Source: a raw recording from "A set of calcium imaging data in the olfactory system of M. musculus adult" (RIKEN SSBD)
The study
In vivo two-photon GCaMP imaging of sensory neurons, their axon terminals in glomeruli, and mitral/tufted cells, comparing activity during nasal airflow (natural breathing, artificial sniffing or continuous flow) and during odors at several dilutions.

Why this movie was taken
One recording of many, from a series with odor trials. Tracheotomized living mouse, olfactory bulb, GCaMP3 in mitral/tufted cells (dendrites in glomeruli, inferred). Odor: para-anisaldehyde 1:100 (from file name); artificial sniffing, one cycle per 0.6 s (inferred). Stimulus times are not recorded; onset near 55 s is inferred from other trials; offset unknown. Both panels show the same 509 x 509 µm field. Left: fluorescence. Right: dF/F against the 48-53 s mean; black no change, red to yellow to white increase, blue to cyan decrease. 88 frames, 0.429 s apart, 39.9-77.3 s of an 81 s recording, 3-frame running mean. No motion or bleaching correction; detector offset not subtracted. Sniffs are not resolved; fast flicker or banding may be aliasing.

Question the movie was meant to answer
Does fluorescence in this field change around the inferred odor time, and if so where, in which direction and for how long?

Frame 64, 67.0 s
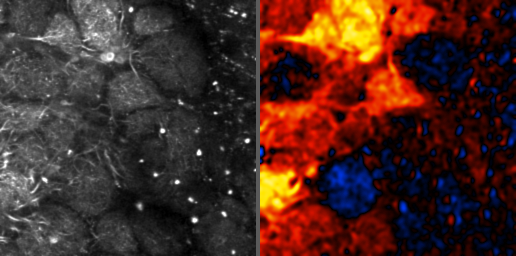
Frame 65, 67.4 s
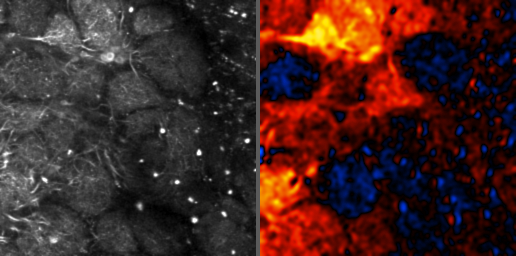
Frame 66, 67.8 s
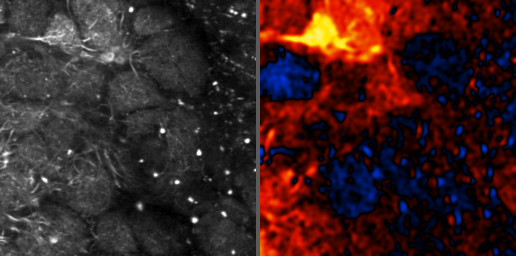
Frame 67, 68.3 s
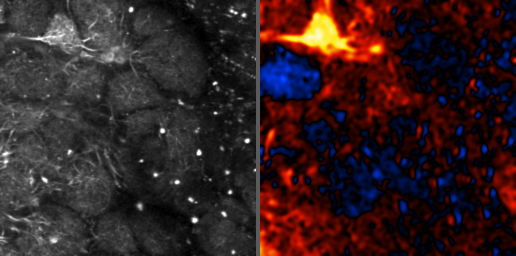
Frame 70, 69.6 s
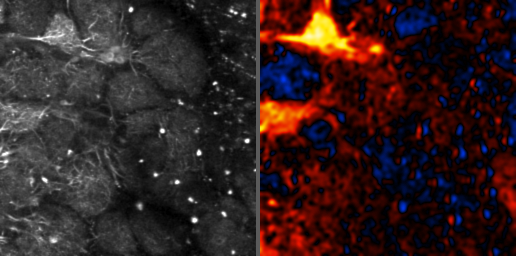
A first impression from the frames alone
The late responder reverses its decline and brightens in the same frame in which its neighbours begin to collapse. Seen: its calcium goes from about 65% at 67.0 s to about 100% at 68.3 s while the adjacent top glomerulus collapses, then fades. It was also the slow one at onset, peaking near 57.9 s. Inference: the immediate reversal fits release from inhibition exerted by co-active neighbours, or relief of receptor block or adaptation as concentration falls. The shorter latency than in the left-edge glomerulus suggests the two off responses may differ in mechanism.

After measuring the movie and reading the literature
One smell unit rebounds as the odor ends
In one mouse's smell centre, one small unit that is slow to respond to an odor brightens again within about half a second of its neighbours switching off, in all three trials examined; why it does so is untested.

What cannot be settled comes first. The cause of this rebound needs sensory-terminal imaging, odor dilutions, GABA block, varied durations and valve times; none is available. What follows is seen in one glomerulus, in three trials of one odor in one field.

Most glomeruli that respond to the odor rise quickly, decline, and collapse near 67.4-68 s, presumably at odor offset. One small triangular glomerulus beside the large top one behaves differently. It reaches half of its first peak 0.5-0.8 s later, declines, then brightens as the others collapse, from about 0.93 to 1.41 dF/F, before fading over seconds. This happens in 3 of 3 trials, with rises of 0.45, 0.51 and 0.69. Among strong ON responders it is the only one rising at once: 1 of 11, 1 of 10 and 1 of 11.

The change is about five to six times the largest equal-length rise before the odor and flips sign sharply at the border with its dimming neighbour, so bleed-through is excluded. Frame averaging cannot create it, but it limits timing to about one frame. The rise trails the median collapse by 0.18-0.25 s, below that limit, so which moves first is unknown.

It is not the only glomerulus combining both signs. The right-edge one has a weak ON response (0.22-0.31) and an immediate rise in all three trials, and the left-edge one rebounds about two seconds later. A glomerulus dimmed or unchanged during odor also rises at offset. So the "late responder" is the strongest immediate case here, not a class of its own.

Release from inhibition (about 40%) is my leading inference, barely ahead of a rebound already present in sensory input (about 38%). The slow onset without overshoot favours inhibition. Against it, an equally adjacent glomerulus falls at that moment, slow onset hardly predicts rebound across tiles (rho 0.08-0.13), and in one trial the top neighbour fell 0.48 s later than in the main movie while the rebound did not move. Glutamate input and mitral/tufted calcium are reported closely matched (PMC8059884), which favours the input account.

The nearest paper opened, PMC13066794, reports offset responses in mouse mitral/tufted glomeruli, nearly exclusive of onset responses. What remains new is a single glomerulus with a strong onset response and a rebound of similar size: a modest case of a known kind. The probable source paper could not be opened and may plot it.

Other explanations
1. Non-monotonic sensory input (receptor block, saturation or spike inactivation at 1:100, with rebound as concentration falls). About 38%. For: multi-second rebound fits washout of a sticky odor; PMC8059884 found glutamate input and M/T calcium highly correlated, little evidence for M/T suppression by lateral or feedforward inhibition. Against: no early overshoot in 3 of 3, though a fast concentration rise could hide it.
2. Late odor access plus cell-intrinsic rebound, or cortical feedback. About 14%. Late access alone does not give a second rise.
3. Valve-switch change in flow or pressure. About 6%. Would need flow traces. Among strong ON glomeruli only this one rises at once, but weakly or non-responding ones also rise then (right edge +0.28, +0.33, +0.41; suppressed glomerulus +0.18, +0.15, +0.10), so it is not excluded.
4. Processing. Below 2%. A 3-frame mean cannot make a dip and a 0.45-0.69 rise lasting seconds, but it blurs order and latency by about 0.4 s. The 48-53 s baseline sets scale, not the reversal. The excerpt ends at 77.3 s and does not cut the event. Aliasing of 0.6 s sniffs gives flicker of SD 0.05-0.06, far smaller. Gamma and contrast offset change percentages, not direction. Bleed from the top glomerulus has the wrong sign.
The reader's inference that the left-edge OFF response has a different mechanism because it is later is untested: the delay is seen (69.5, 69.5, 69.9 s), but latency does not identify mechanism.

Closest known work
Nearest: PMC13066794 (opened), two-photon GCaMP6f of mouse M/T dendrites in glomeruli: OFF responses lasting seconds, anticorrelated with ON, in nearly mutually exclusive ensembles; rebound excitation of glomeruli after suppression is mentioned. Same: M/T glomerular OFF excitation. What is left: one glomerulus with a strong ON response and a rebound 0.84, 0.98 and 1.32 times its onset peak.
PMC3578271 (opened): offset-locked responses in mouse juxtaglomerular neurons, checked with three durations. Differs: single cells, OFF without the strong ON.
PMC11908152 (opened): non-monotonic M/T concentration responses; no offset dynamics in the passages read.
PMC8059884 (opened): diverse glutamate input to M/T cells including slow facilitation; supports the input rival.
PMC8127944 (opened): cites inhibition-induced rebound in tufted cells.
PMC7335155, PMC5719977, PMC5890244 (opened): no offset rebound found with the terms searched.

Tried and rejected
Unmixing the 3-frame mean to recover order: odor-period frames too aliased. Lateness as predictor of OFF change: rho 0.09, 0.08, 0.13, p 0.19, 0.27, 0.045; too weak to use. Plateau correlation as a sign of inhibition: +0.71, +0.52, +0.59 at a one-frame lag and zero-lag values of -0.30, -0.32, +0.03, as aliased sniff phase could give. Rise against top-glomerulus fall: 0.45, 0.51, 0.69 against 1.01, 0.98, 1.09; three trials, not interpretable. Locking to the top glomerulus alone: fails in movie 8. Fall times for the left-edge ROI (69.38, 65.82 s) are not meaningful because it falls and then rises. My earlier statement that the covering tiles were always the top risers is withdrawn: in movies 7 and 8 an edge tile each (right edge 0.33; bottom-left 0.20) ranks among them.

